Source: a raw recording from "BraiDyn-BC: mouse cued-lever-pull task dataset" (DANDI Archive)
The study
25 water-restricted, head-fixed mice learned over 15 sessions to pull a lever with the right forelimb within 1 s of a tone and hold it for a water drop, while the dorsal cortex was imaged. The collection was made to relate cortex-wide activity to movement and to behavioural change during learning.

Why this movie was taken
It is one of many recordings, not chosen for its content. Awake male VGluT1-Cre::Ai162 mouse VG1-GC#51, training day 5; GCaMP6s in excitatory neurons reports population calcium, imaged through the intact skull. Olfactory bulbs at top, visual cortex at bottom, left hemisphere on the left. Left panel: blue-excited fluorescence. Right panel: blue minus violet dF/F against each pixel's 25th percentile in the clip, -4.9% (black) to +20.3% (white); some blood-flow signal remains on vessels. 199 frames, about 0.3 s apart (9 raw frames averaged), 0 to 59.4 s; brief events are blurred. Scale not recorded. Tones with successful pulls: 3.9, 24.9 s; water: 4.1, 25.2 s. Longer pulling bouts: 4.1-6.5, 9.8-12.5, 14.9-16.3, 25.2-28.2, 43.8-45.0, 50.3-53.2 s, with shorter ones between. Licks at the start of many bouts. Load-sensor movement is highest at 26-28 s.

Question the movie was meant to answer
Does activity across the dorsal cortex change around tones, pulls, licks and other movement, and if so where and when?

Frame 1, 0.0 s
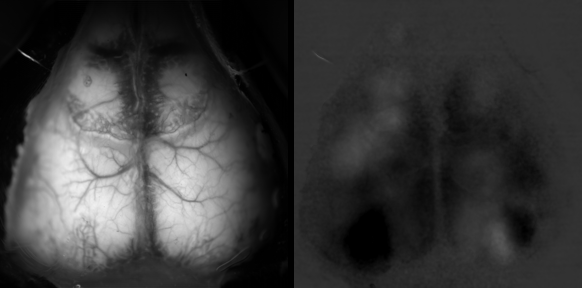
Excitatory neurons across both cortical hemispheres carry GCaMP6s, which brightens when spiking and synaptic drive let calcium into their somata and neuropil, so each pixel pools many cells, weighted toward the upper layers. Frontal motor areas lie anteriorly, somatosensory cortex behind and lateral to them, retrosplenial cortex along the midline and visual cortex at the back; pial vessels and the midline sinus absorb light and stand out dark in the raw fluorescence. In mice, these areas exchange signals through long-range corticocortical, callosal and thalamic loops, and movement often engages many of them at once. Right-forelimb pulls should draw chiefly on the left, contralateral sensorimotor cortex; the recording can show whether tone, pull and lick recruit that region or the whole dorsal cortex.

Now, about 4 s before the first rewarded tone, the cortex is mostly quiet, near or below its low reference level. Left frontal and sensorimotor cortex is mildly active in an oblique band, with little matching signal on the right. Left posterior, probably visual, cortex is well below its reference, while the right holds a small active patch beside a depressed one. This patchiness probably reflects spontaneous activity, although uncorrected blood-volume changes could contribute to the deep posterior lows.

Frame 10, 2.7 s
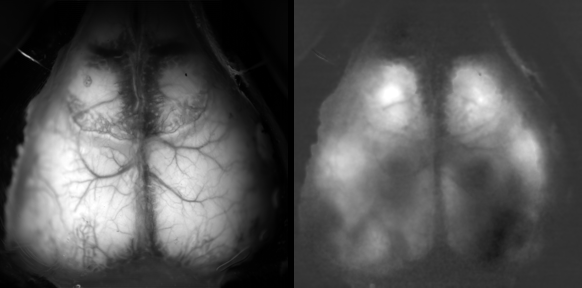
Frontal motor cortex fires in two bouts before any tone, and the second recruits much more of the cortex. Around 1.2 s, excitatory populations in both frontal areas brighten together, with weaker lateral sensorimotor signal, while posterior cortex sinks, most deeply on the left. Frontal activity falls by more than half by 1.8 s. The second bout then starts at the back: by 2.1 s left posterior and retrosplenial cortex is already active while frontal cortex is still fading. Frontal and lateral, probably face and whisker, cortex follow and peak by 2.7 s. Two central patches, perhaps trunk or hindlimb cortex, and right posterior cortex lag.

Because the first tone is still over 1 s away, this is not a cue response. A brief lever pull is recorded at 2.8 s, within the peak frame, so the second bout probably accompanies a self-initiated pull; it begins before the lever moves, which fits preparation, arousal or facial movement. No pull or lick is recorded with the first bout. Near symmetry argues against a right-forelimb command alone, and callosal and shared thalamic or neuromodulatory input probably couple the hemispheres. Left posterior cortex swings from its low to bright within about 0.3 s, too fast for blood volume alone, so neural activity must contribute.

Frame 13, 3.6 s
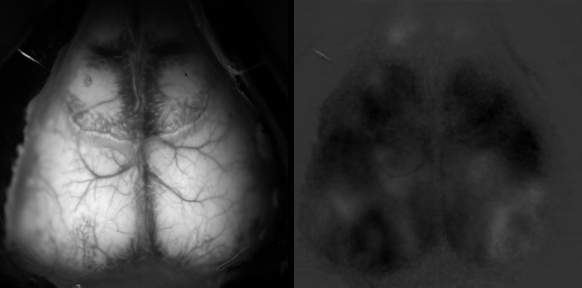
The cortex-wide bout shuts down just before the tone, with frontal populations falling first and the medial and posterior areas last. Frontal and lateral cortex drops steeply by 3.0 s, just after the brief pull recorded at 2.8 s, while the two central patches, probably trunk or hindlimb cortex, and right posterior cortex fill in. By 3.3 s frontal cortex is near reference, and weak activity remains in the right central patch, left posterolateral cortex and a ring in right posterior cortex. The central patches therefore joined only after the pull, which fits sensory feedback from the movement better than a command for it.

At 3.6 s, frontal and lateral sensorimotor cortex on both sides and left posterior cortex lie below reference. Loss of excitatory drive, perhaps with inhibition after the bout, probably explains most of the fall; incompletely corrected blood volume may deepen it, since GCaMP6s itself decays slowly. A faint focus over the left olfactory bulb may reflect sniffing. The first tone, at 3.9 s, will therefore arrive in a largely quiet sensorimotor cortex, so a rise there should stand out.

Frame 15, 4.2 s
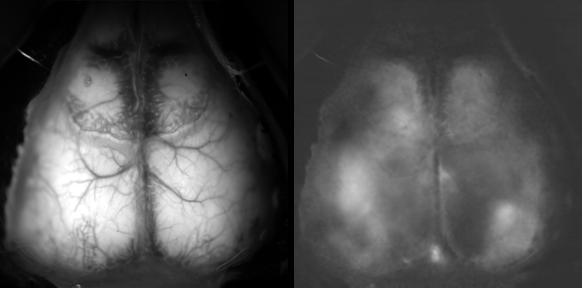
The cortex switches from quiet to broad activation around the first tone, rewarded pull and water delivery, with the left hemisphere leading. In the 3.9 s frame, which spans the tone and the first pull and lick contacts (4.1 s), excitatory populations brighten in left medial frontal motor cortex and more strongly in a left lateral, probably whisker somatosensory, focus, while right frontal cortex stays low. By 4.2 s both frontal areas are active, the left more strongly, and right lateral sensorimotor cortex has recovered from its low.

The left bias fits a right-forelimb pull, but left anterolateral cortex, nearer the expected forelimb area, stays relatively weak, and the left lateral focus could be whisker input. The left lateral and right posterior foci were already faint at 3.6 s, so the tone may have amplified ongoing activity rather than started it. Later bilateral spread probably reflects callosal and thalamic recruitment, with arousal and the recorded licking contributing; 0.3 s averaging cannot separate tone, pull and reward. Bright spots beside the midline sinus appear as licking starts, so they probably report venous pressure or tissue movement rather than neurons.

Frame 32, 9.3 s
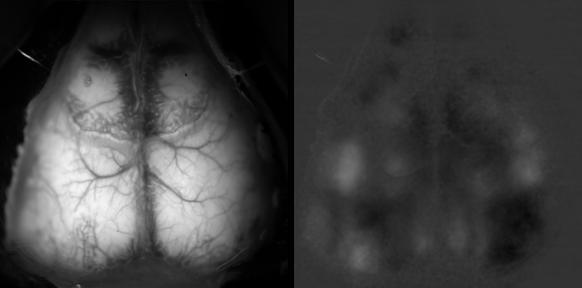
Activity moves from frontal motor cortex into central somatosensory and then posterior cortex as the 4.1–6.5 s pulling bout, with licking until 6.2 s, runs its course. By 5.1 s the left lateral focus has faded, while both central patches and right anterolateral sensorimotor cortex stand out; the central patches strengthen through 6.6 s, most intensely on the left. The left excess fits a right-forelimb pull, but strong bilateral recruitment of probable hindlimb and trunk cortex suggests postural effort and sensory feedback, in step with the strong load-sensor movement.

Posterior, probably visual, cortex surges at 6.6–6.9 s, after pulling and licking end, and outlasts the bout, perhaps through arousal, while left olfactory bulb signal could reflect sniffing. Frontal cortex drops below reference by 7.5 s, and most cortex is quiet by 8.4 s; GCaMP6s decay and blood volume shape this tail. The midline bright spot stays until 6.3 s and fades as licking stops, supporting a lick-linked venous or movement origin.

At 9.3 s, both lateral, probably whisker, areas are active before the next listed bout, perhaps with whisking, while right posterior cortex falls deeply.

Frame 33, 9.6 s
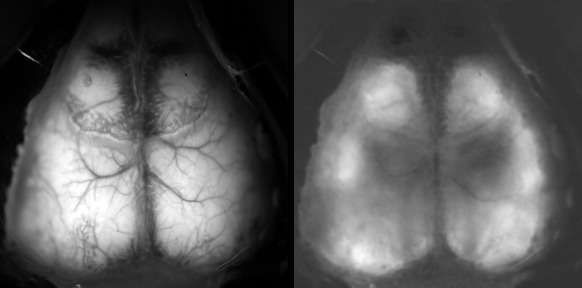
Excitatory populations across most of the dorsal cortex switch on together within about 0.3 s, around the start of the 9.8 s pulling bout and with no tone. Both frontal motor areas rise from near reference to bright, and the lateral, probably whisker, areas strengthen. The lateral and left posterolateral foci already active at 9.3 s were therefore probably the leading edge of this event.

Right posterior, probably visual, cortex swings from its deep low to strong activity, too fast for blood volume alone. This suggests synchronized drive from thalamus and arousal-linked neuromodulators, spread through cortical connections.

Central somatosensory cortex, probably limb and trunk, stays comparatively quiet, lowest on the right, so a uniform light change cannot explain the pattern. The same areas lagged in the 2.4–2.7 s bout, fitting feedback that follows movement. Near symmetry points to general movement or arousal rather than a right-forelimb command alone, and shows that a tone is not required.

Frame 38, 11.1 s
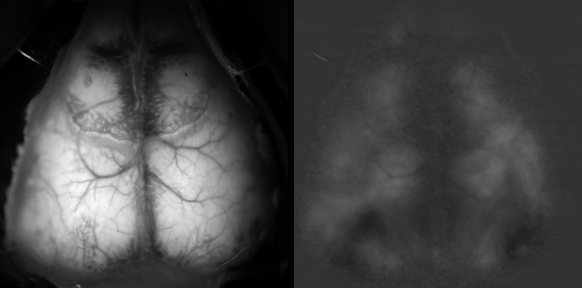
The cortex-wide activation collapses within about 1.5 s although the pulling bout lasts until 12.5 s, so continued pulling does not keep these excitatory populations active. The burst could mark pull onset, but licking lasted only from 9.8 to 10.1 s, so the fall could equally follow the end of licking. Frontal motor cortex fades first, nearing reference by 10.5 s. The two central patches, probably hindlimb or trunk cortex, rise from their relative low at 9.6 s to stand out by 10.2–10.5 s, slightly stronger on the right. This third repeat of frontal-then-central order supports delayed postural or sensory feedback, and the lack of left excess argues against a right-forelimb signal alone.

Posterior, probably visual, cortex dims at 9.9 s, brightens again in a narrower zone by 10.5 s, then falls; by 11.1 s its lateral parts lie below reference on both sides. Withdrawal of excitatory drive, perhaps with local inhibition, probably explains the drop, with delayed blood volume deepening it. Faint olfactory bulb signal from 10.5 s may again reflect sniffing. Weak central and right lateral activity persists, perhaps from ongoing movement and slow GCaMP6s decay.

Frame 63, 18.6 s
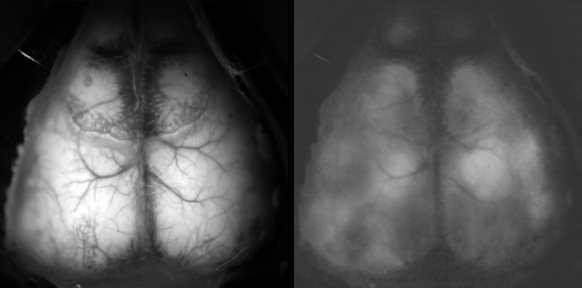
Frontal and lateral sensorimotor cortex swings from deep suppression to new activations, and the frontal-to-central sequence repeats around the 14.9–16.3 s pulling bout. At 11.7 s, with pulling still under way, central, retrosplenial and posterior cortex brightens again without frontal cortex. By 12.3 s both anterior areas lie far below reference while the central patches stay weakly active, although delayed blood volume may deepen the low.

Anterior cortex is active again by 13.5 s and peaks near 14.1 s, about 0.8 s before the next pull, with no pull or lick recorded meanwhile. This fits preparation, whisking or arousal better than execution. Retrosplenial cortex joins by 14.4 s. At 15.0 s, as pulling and licking begin, frontal and retrosplenial cortex are bright, while the right central patch has a dim core; bright sinus edges again coincide with licking. By 16.2 s frontal cortex is low and the central patches are active, more strongly on the right, ipsilateral to the pulling limb, so posture or feedback from other body parts probably contributes.

After a quiet 17.4 s, most cortex reactivates with a short pull at 18.0–18.6 s and licks at 18.0–18.3 s, without a tone. The central patches lead in strength at 18.6 s, right above left, fitting movement-linked feedback.

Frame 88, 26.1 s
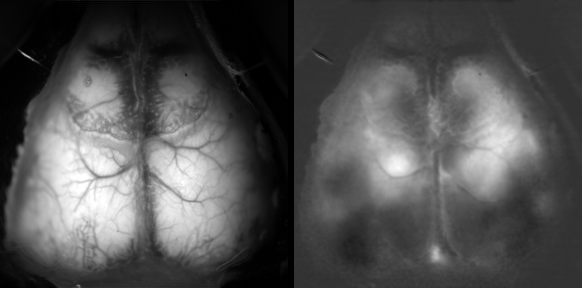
The second rewarded pull drives central somatosensory and right anterolateral sensorimotor cortex strongly, repeating the pattern seen 1.2 s after the first tone. The central patches rise with pull and lick onset (25.2 s) and are bright by 25.5 s. Excitatory populations in the left patch, probably hindlimb or trunk cortex, are the most intense at 26.1 s, while medial frontal cortex is comparatively weak and left posterior, probably visual, cortex lies near or below reference. This timing fits postural effort, sensory feedback and licking as body movement builds. Bright sinus edges accompany the licks, so movement or vascular signal contributes locally.

Earlier, the central patches strengthen again by 20.1 s with a brief pull and lick at 19.7–20.0 s. Then, with no pull or lick recorded, activity alternates: a frontal-lateral arc at 21.9–22.2 s, then a cortex-wide surge at 23.1–24.0 s that starts in posterior cortex. The central patches stay relatively low at 23.4 s and fill in by 24.0 s, so this order does not require a recorded pull. At the tone, 24.9 s, sensorimotor activity is fading and no new response appears; paired posterolateral foci were already present by 24.3 s, so they do not report the sound.

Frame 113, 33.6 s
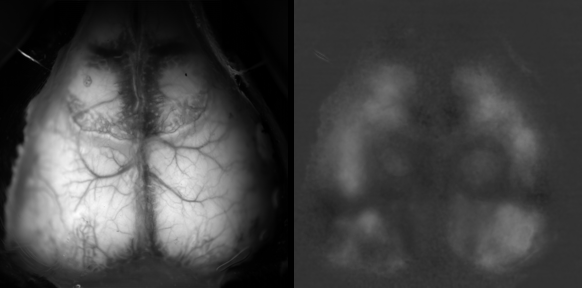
Central somatosensory cortex stays strongly active through the most vigorous body movement, while frontal activity recedes. At 27.3 s, excitatory populations in both probable hindlimb and trunk patches are intense, continuous with posterolateral cortex, and still bright at 28.5 s, just after pulling ends; lateral frontal cortex falls to or below reference by then, lowest on the left. This supports sustained bilateral postural drive and feedback, with slow GCaMP6s decay extending the tail.

By 30.0 s the central patches have largely quieted while a frontal-to-lateral arc, probably premotor and whisker or face sensory cortex, builds before any new movement is recorded. By 31.2 s most sensorimotor cortex fires during a tone-free pull (30.7–31.8 s) with licking (30.6–31.5 s). Frontal cortex drops below reference by 32.4 s while the central patches outlast it, so the staggered shutdown recurs. Olfactory bulb signal appears in these late phases, perhaps from sniffing as movement subsides.

At 33.6 s the arc returns, with no pull or lick and little body movement, alongside right-dominant posterior, probably visual, activity. Its alternation with the central patches suggests separate networks rather than one global arousal signal: the arc can run without gross movement, whereas the patches follow it.

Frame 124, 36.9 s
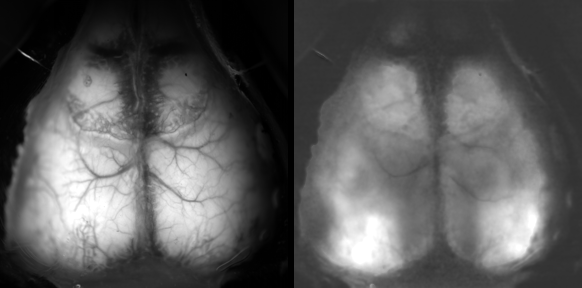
Posterior, probably visual, cortex builds to one of its strongest activations so far, without a tone but alongside two short pulls. The frontal-lateral arc peaks near 34.2 s together with the retrosplenial strips, while the right central patch is low. By 34.8 s the arc is fading and a depressed band lies behind it. A pull at 35.3–35.8 s with a lick at 35.4 s then comes with renewed frontal activity, and the central patches rise after it, the right standing out from 35.7 s, so the frontal-then-central order recurs with movement.

Posterior populations grow from a narrow left strip and a right lateral focus at 35.7 s to broad bilateral activity by 36.3 s, even as frontal and left lateral cortex falls below reference. They therefore probably have their own drive, such as visual thalamic input or arousal-linked gain. At 36.9 s frontal and lateral cortex reactivates within about 0.3 s, too fast for blood volume alone, as a brief pull without licking is recorded, and posterior cortex brightens further, most on the left. This fits a pull-linked or arousal event on top of the posterior activity; overall body movement stays low. Vessels stay dark over bright tissue, as expected if they mask its fluorescence.

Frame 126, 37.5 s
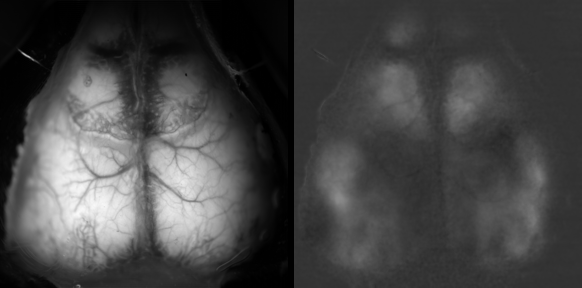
The cortex-wide activation shuts down in about 0.6 s, but this time posterior cortex leads the fall and the frontal-lateral network outlasts it. The intense populations in probable visual cortex dim sharply by 37.2 s, while both frontal motor areas and the left lateral focus hold much of their activity. By 37.5 s the retrosplenial strips and central cortex are near reference, leaving paired medial frontal patches, lateral, probably whisker, strips and weak posterior activity.

The central patches do not take over as frontal cortex declines, and a band in front of the right one lies slightly below reference. The frontal-then-central order is therefore not obligatory, perhaps because this event lacked strong postural movement. Persistent left olfactory bulb signal fits whisking or sniffing, though neither is observed.

Such a fast fall implies abrupt loss of shared drive, with slow GCaMP6s decay blurring its onset. The dark vessel traces fade with the tissue signal, so vessels masking fluorescence may explain them as well as residual blood signal.

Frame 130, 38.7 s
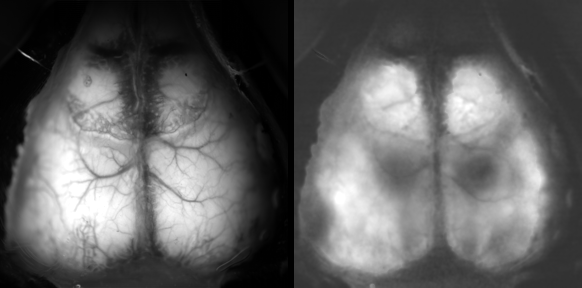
Excitatory populations swing from widespread suppression to the strongest cortex-wide activation so far, with no tone but with a brief lever pull recorded at 38.5–38.7 s. The last frontal and lateral activity nearly disappears by 37.8 s, and lateral sensorimotor cortex sinks deeply at 38.1 s, more extensively on the left. By 38.4 s both frontal areas, the lateral strips, retrosplenial and posterior cortex have brightened together, and by 38.7 s frontal and left lateral cortex are intense.

This reversal is too fast for blood volume alone, so shared thalamic or arousal-linked drive probably returns abruptly with the pull. The movement is small, with no licks and low load-sensor signal, so the size of the surge does not scale with body movement. Repeated lows and surges could also reflect intrinsic cortical alternation between quiet and active states.

The central, probably hindlimb or trunk, patches lag again, the right one most clearly; they may lack postural input in so small a movement or be locally inhibited. Olfactory bulb signal vanishes by 38.1 s and stays weak through the surge, so its drive is at least partly separate.

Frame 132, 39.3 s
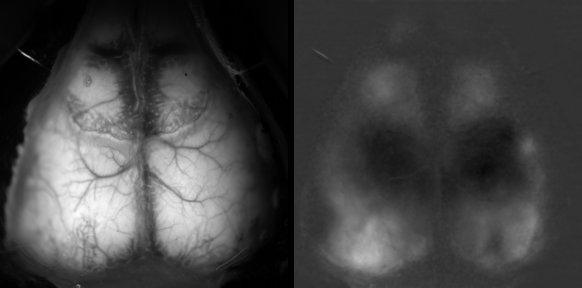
The cortex-wide surge collapses within about 0.6 s, and central somatosensory cortex sinks below reference without the delayed rise that followed several earlier bouts. At 39.0 s excitatory populations have dimmed almost everywhere, with medial frontal and left lateral cortex still the strongest. By 39.3 s weak frontal foci, a small right lateral, probably whisker, focus and posterior, probably visual, cortex remain, the last most active on the left. Posterior cortex outlasts the rest here but led the fall at 37.2 s, so no fixed shutdown order holds.

Shared drive probably stopped near 38.7 s. The central patches, deepest on the right, were already the least active, so weak input or local inhibition, without strong postural feedback, could explain their low; delayed blood volume may deepen it. Vessels there, dark against active tissue, now look slightly brighter than the depressed tissue, favouring masking of fluorescence over residual blood signal. Left olfactory bulb signal returns as cortex falls, perhaps with sniffing, again separate from the surge.

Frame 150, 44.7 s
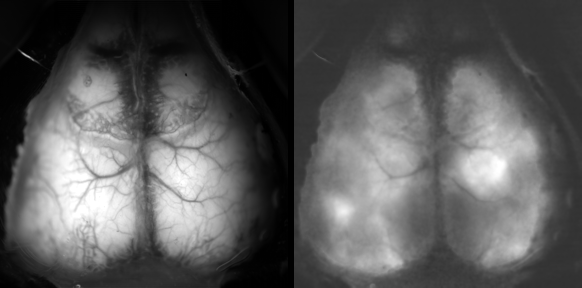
Central somatosensory cortex becomes the strongest site of activity during the 43.8–45.0 s pulling bout, after the cortex has swung between deep lows and surges. At 40.2 s left lateral and central cortex is far below reference while right posterior cortex stays active. At 40.5–40.8 s most cortex then surges, frontal, lateral and posterior areas most and the central patches least, as a brief pull without licks is recorded (40.6–40.8 s); only remnants are left by 41.1 s. By 42.0 s nearly all but anterior frontal cortex is suppressed, most extensively on the right. Broad, posterior-weighted activity returns by 42.9 s with another brief pull at 42.7 s, and the central patches build by 43.2 s. Neural drive probably dominates these swings, with blood volume perhaps deepening the lows.

At bout onset both central patches are active while right frontal cortex is low; frontal cortex brightens by 44.4 s as licks are recorded. It therefore need not mark pull onset. By 44.7 s the right patch, ipsilateral to the pulling limb, is most intense, fitting left-sided hindlimb or trunk bracing and feedback, although neither is observed. A left posterolateral focus is also bright, perhaps from whisker or other sensory input, while posterior medial cortex stays weakest.

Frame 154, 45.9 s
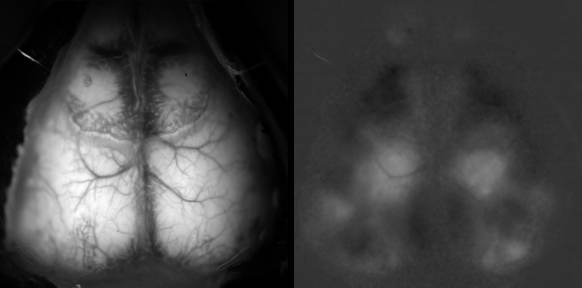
Excitatory populations in the right central patch peak as the pulling bout ends at 45.0 s. The shutdown then starts in front and leaves both central patches as the main survivors. The peak is strongest along the right patch's lateral edge and extends into anterolateral sensorimotor cortex, perhaps adding left-forelimb bracing to the suspected hindlimb or trunk input. By 45.3 s lateral frontal cortex has dimmed while medial frontal strips hold on; by 45.9 s frontal cortex is below reference laterally and near it medially.

The right excess disappears as the two patches fade to similar levels, so that extra drive was probably tied to the movement, while slow GCaMP6s decay and lingering postural feedback sustain both patches. The left posterolateral focus fades alongside them, and a right posterior focus persists.

Posterior medial, probably retrosplenial, cortex reaches only about a third of the central signal at the peak and is at or just below reference by 45.9 s, so it takes little part in this bout. Left olfactory bulb signal peaks around 45.0–45.3 s, again late in the event.

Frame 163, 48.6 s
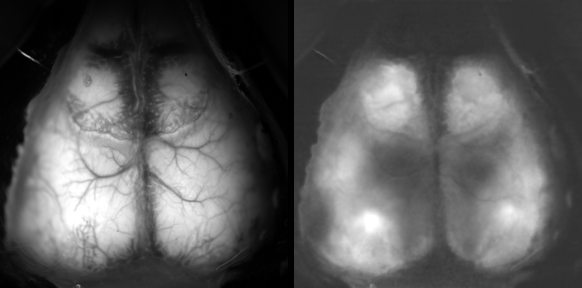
The cortex passes through two surges that share a frontal-lateral core but recruit different partners; a brief pull is recorded with the first (46.7–46.9 s), and no tone, pull or lick with the second. After the central patches fade, frontal and lateral, probably whisker, populations fire strongly by 46.8 s while most posterior cortex stays low. By 47.4 s only the central patches stand out, the right most strongly, so frontal-then-central order recurs after a real but small movement. Lateral cortex then sinks to a deep low by 48.0 s.

By 48.6 s the same core reactivates, but now with posterior, probably visual, cortex most intense, especially on the left, while the central patches are left out. Posterior foci brighten first on both sides, by 48.3 s, the left near a weak patch already present at 48.0 s beside a deep low. This swing is too fast for blood volume alone. Body movement in these seconds is among the lowest of the clip, so an arousal shift, whisking or intrinsic cortical drive fits better than a pull, and the missing central response fits the absence of postural input. The next long bout is still 1.7 s away, so preparation is possible but unproven.

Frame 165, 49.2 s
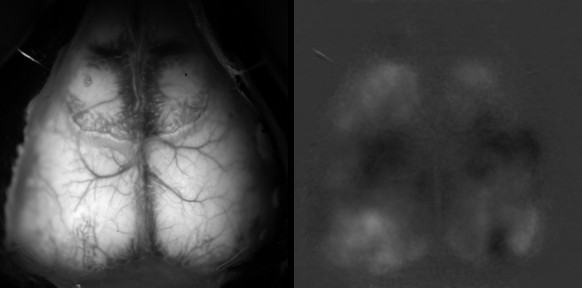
The cortex-wide surge shuts down within about 0.6 s, and the central, probably hindlimb or trunk, patches sink below reference instead of taking over. Excitatory populations dim almost everywhere by 48.9 s, including the intense left posterior focus. This fits abrupt loss of shared drive, but the fall is steep for slow GCaMP6s, so residual blood or movement signal may contribute.

By 49.2 s the survivors are mostly on the left: a weak frontal-to-anterolateral band and a posterior, probably visual, patch. Right sensorimotor cortex falls below reference out to its lateral edge, and a low pocket opens in right posterior cortex beside a still-active lateral strip. The hemispheres therefore rise together but shut down unevenly, perhaps through local differences in inhibition or input.

As at 39.3 s, the missing central rise suggests that these patches need separate, perhaps postural, input. The left bias comes 1.1 s before the next long bout, too early to assign to right-forelimb preparation.

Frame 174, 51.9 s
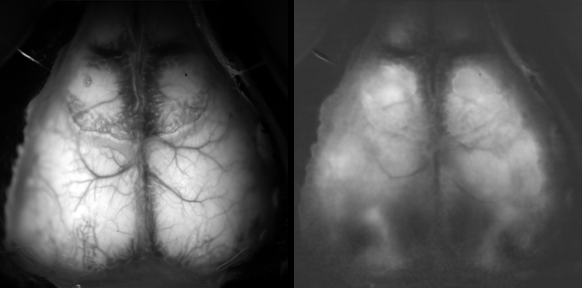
The cortex swings from a deep low into two separate surges within one pulling bout, each led by a different network. Lateral and right posterior populations sink further by 50.1 s, while an oblique frontal band stays weakly active. At bout onset, 50.3 s, frontal, anterolateral and retrosplenial areas brighten together, although right posterolateral cortex is still deeply low at 50.4 s. Licks follow at 50.6–50.8 s, and by 51.0 s the central patches and anterolateral sensorimotor cortex dominate, again more strongly on the right, fitting the suspected left-sided bracing and its feedback.

This activity recedes by 51.6 s, then frontal and lateral, probably whisker, cortex surges within 0.3 s while the central patches remain active. Such recruitment during continued pulling shows that these populations do not respond only at pull onset. The most intense frontal focus is on the left, perhaps reflecting right-forelimb drive or a change in the pull; whisking is possible, but no lick contacts are recorded then. Retrosplenial cortex takes part only at onset and posterior medial cortex is left out of the second surge, so it is not one uniform arousal signal.

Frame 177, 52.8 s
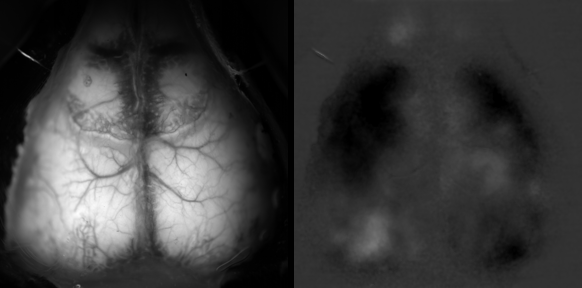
The second surge shuts down within about 0.9 s while pulling is still listed, so continued pulling does not keep these excitatory populations active. Frontal and left lateral cortex dims first; by 52.2 s the right central patch and its lateral neighbour are strongest, again ipsilateral to the pulling limb and fitting lingering bracing feedback. By 52.5 s lateral frontal cortex is below reference, while medial frontal strips, the right central patch and a right lateral focus hold on.

By 52.8 s both anterolateral areas are deeply suppressed, most extensively on the left. The left frontal focus was therefore brief, perhaps tied to a movement change rather than sustained right-forelimb drive. Lost input and local inhibition probably contribute, with delayed blood volume perhaps deepening the low.

Left posterior, probably visual, cortex brightens as its right counterpart sinks, so posterior drive is separate and lateralized. Olfactory bulb signal, stronger on the left, peaks around 52.5 s, again during a shutdown, perhaps with sniffing.

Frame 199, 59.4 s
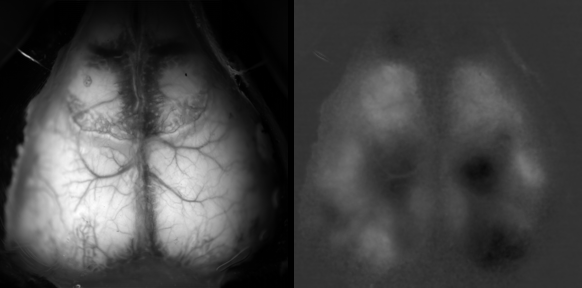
The cortex keeps alternating after the last long bout ends at 53.2 s, with no further tone, so neither cue nor sustained pulling is needed to drive it, though two short pulls are recorded. By 54.0 s lateral and posterior populations are deeply low, including the left posterior area active at 52.8 s. The frontal-lateral arc, probably face premotor and whisker sensory cortex, then fires at 54.9 s, about 0.7 s before a pull; at 57.3 s, with a brief pull; and at 59.4 s, with no event recorded. Its posterior partners differ: both sides, then mainly a small left focus, then left with the right low.

The central, probably hindlimb or trunk, patches are low at 54.9 and 59.4 s and weak with the lick-free pull at 57.3 s, but join broad activity at 55.8–56.1 s, during a pull with licking (55.6–56.2 s). At 58.2 s frontal and central cortex sinks while the retrosplenial strips stay weakly active.

Overall, sharp frontal-lateral surges cluster at pull onsets, rewarded or not, but some precede pulls or occur without one, while central activity follows body movement. Shared facial-movement or arousal drive, plus separate postural and visual inputs, probably explains this better than a right-forelimb command alone; a single clip cannot isolate tone, lick or reward.

